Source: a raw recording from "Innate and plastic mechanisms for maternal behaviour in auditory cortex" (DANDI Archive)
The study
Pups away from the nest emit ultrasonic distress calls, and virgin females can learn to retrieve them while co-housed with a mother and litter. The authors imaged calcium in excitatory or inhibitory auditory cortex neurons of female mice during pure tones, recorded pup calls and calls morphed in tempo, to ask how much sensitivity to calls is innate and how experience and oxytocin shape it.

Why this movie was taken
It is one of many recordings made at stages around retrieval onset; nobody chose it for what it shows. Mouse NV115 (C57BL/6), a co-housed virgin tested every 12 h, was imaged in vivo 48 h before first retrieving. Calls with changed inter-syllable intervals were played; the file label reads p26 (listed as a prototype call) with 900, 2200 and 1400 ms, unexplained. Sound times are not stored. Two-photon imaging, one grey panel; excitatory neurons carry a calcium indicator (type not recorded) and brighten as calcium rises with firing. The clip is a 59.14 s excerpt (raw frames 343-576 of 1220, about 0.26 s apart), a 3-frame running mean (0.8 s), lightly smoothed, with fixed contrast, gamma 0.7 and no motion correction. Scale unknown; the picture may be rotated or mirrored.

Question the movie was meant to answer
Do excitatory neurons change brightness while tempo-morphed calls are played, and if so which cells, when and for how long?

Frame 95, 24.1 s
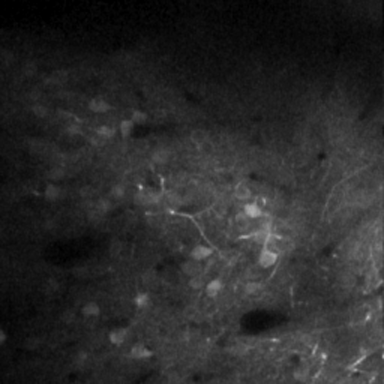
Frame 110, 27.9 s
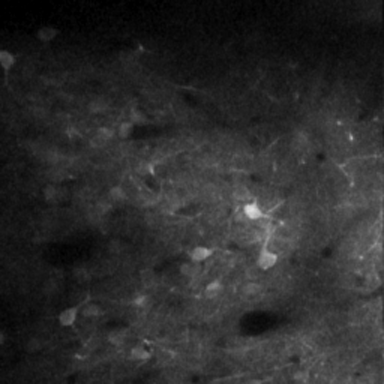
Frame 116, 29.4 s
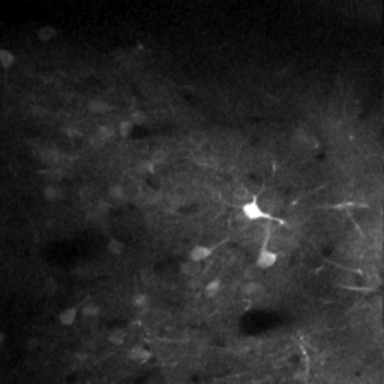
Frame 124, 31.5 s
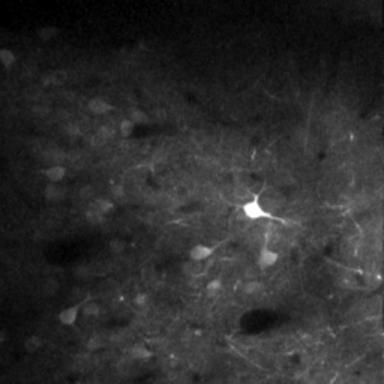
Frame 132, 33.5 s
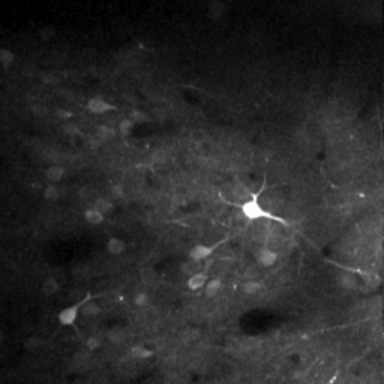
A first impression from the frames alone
A spot at the base of the first burst neuron lights up before three of its rises. Seen in frames: a compact bright point sits at apparently the same place on the soma's lower edge at 21.8 s, at 26.9 s and from 37.9 to 40.5 s, while the soma is dim. The soma then rises at about 23.3-24.1, 27.9 and 41 s. No such point is obvious before the 3 s or 57 s bursts, and a bright soma would hide it. The notes do not mention it. Established: axons often leave the basal soma, excitatory boutons can carry calcium signals, and a neurite seen end-on looks like a dot. Inference: it could be an axon hillock or basal-dendrite hot spot, a bouton of another labelled cell next to this one, or a crossing neurite. A local signal that leads somatic firing by one to a few seconds would be unusual. Three cases by eye are few.

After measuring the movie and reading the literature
Flashing dot probably belongs to passing fibre
A tiny dot at the edge of a nerve cell flashed before three of that cell's six rises in activity in one recording, but in a second recording of the same field it flashed four times with no burst afterwards, and it appears to be part of a separate thin fibre crossing the cell.

Three tests that would settle this could not be run: a z-stack to trace the structure, sound times to separate shared drive, and unaveraged traces from all 1220 raw frames. One result also goes against me: in the main clip the dot does precede the soma more regularly than chance (3 of 3 flashes, p 0.043; lagged correlation 0.56 at 1.5 s), and none of 53 other dots did as well.

The dot is real. At the base of one pyramidal-looking neuron it flashes three times, peaking at 21.8, 26.6 and 38.9 s, at one place to a fraction of a pixel, with a calcium-like rise and fall. The soma rises 2.0-2.6 s after each half-rise, or 1.0 s for the third if a small step is counted. Three of its six rises have no flash before them.

The second recording of the same mouse, stage and field, 713, is the best available test. The dot flashes four more times at the same place, and 0 of 4 flashes are followed by a burst. One is followed by a small 18.6% rise, at the same 2 s lag, near the top of that clip's range. Lagged correlation there is absent (at most 0.09, p 0.39), and pooling both clips gives 4 of 7 flashes with any later rise, p 0.09.

What lights with the dot is a thin process running beside the apical trunk and across the soma to the dot. It appears in the median of seven flashes and brightens in 7 of 7, clearly in 6. In 4 of 4 soma bursts measured by profile, the soma's own trunk brightens five pixels to the left and this process does not. A hot spot on the same cell's axon or dendrite should not behave so.

The imaging could have produced the appearance: two-photon focus is elongated in depth, so a fibre above or below the soma can look like part of it. The 3-frame mean blurs onsets by about 0.8 s, less than the 2 s lead but not negligible against 1.0 s. Choosing a 59 s excerpt and this dot by eye can exaggerate the timing; 713 shows it did not persist. Display clipping near 250 hides the soma's true peaks only.

I conclude at about 87%, for this one dot, that it belongs to another labelled cell's neurite. Axon or dendrite, contact, and any influence on the soma are untested. FISSA (PMC5823956) is the nearest paper I opened and describes exactly this kind of overlap. The record mentions no such spot; the source paper could not be opened. The finding is ordinary.

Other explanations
1. Axon hillock or basal-dendrite hot spot of this neuron that leads firing. For: basal position, main-clip timing. Against: 0 of 4 flashes before a burst in 713, 3 of 6 rises without a flash, linked process not lit in 4 of 4 bursts. About 0.05. 2. Bouton on a fibre that helps to drive this soma. For: neurite evidence, main-clip timing, one small rise at the same lag in 713. Against: pooled over both clips, 4 of 7 flashes are followed by any rise, p 0.09; 713 alone p 0.75; contact unseen. About 0.05 for a real drive. 3. Drift, focus change or a fleck: constant position, slow calcium-like time course, second recording. About 0.01. 4. Fibre and soma share sound or network input, so they were loosely timed in the main clip. It is compatible with the best explanation, could account for the timing there, and cannot be tested without sound times. About 0.2, overlapping the best explanation.

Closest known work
PMC5823956 (FISSA, opened, passages), the nearest: signals of two-photon ROIs are contaminated by surrounding axons, dendrites and sometimes somata. Same kind of overlap; differs in being a method paper without this dot. PMC6664352 (review, opened, passages): boutons carry calcium signals that reflect their own cell's spikes; no dot preceding a soma. PMC8815790 (TUnCaT, not opened, abstract): false transients from neighbouring sources. PMC5221759 (not opened, abstract): model of axon-initial-segment spikes that fail to activate the soma; a host-cell idea, not an imaging result. Left as new: only this single instance, no new principle.

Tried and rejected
Whole-field seed correlation for the parent cell: a soma near (x 140, y 300) correlates in the main clip but is not among the joint peaks of both clips; joint peaks at (303,250) and (351,278) could be another branch, untraced. Zero-lag dot-soma correlation (-0.11 main, 0.04 in 713) is a weak test of a lead, and its main-clip window includes the 24 and 28 s rises; I replaced it by lagged correlation, which went against my reading in the main clip and for it in 713. Baselines for two of the bursts in a check (28 and 41 s) overlap the tail of a flash; with earlier baselines the process still does not brighten. Other dots: 28.5% of 368 flashes were followed by a rise. Not possible: z-stack, sound times, 1220 raw frames.

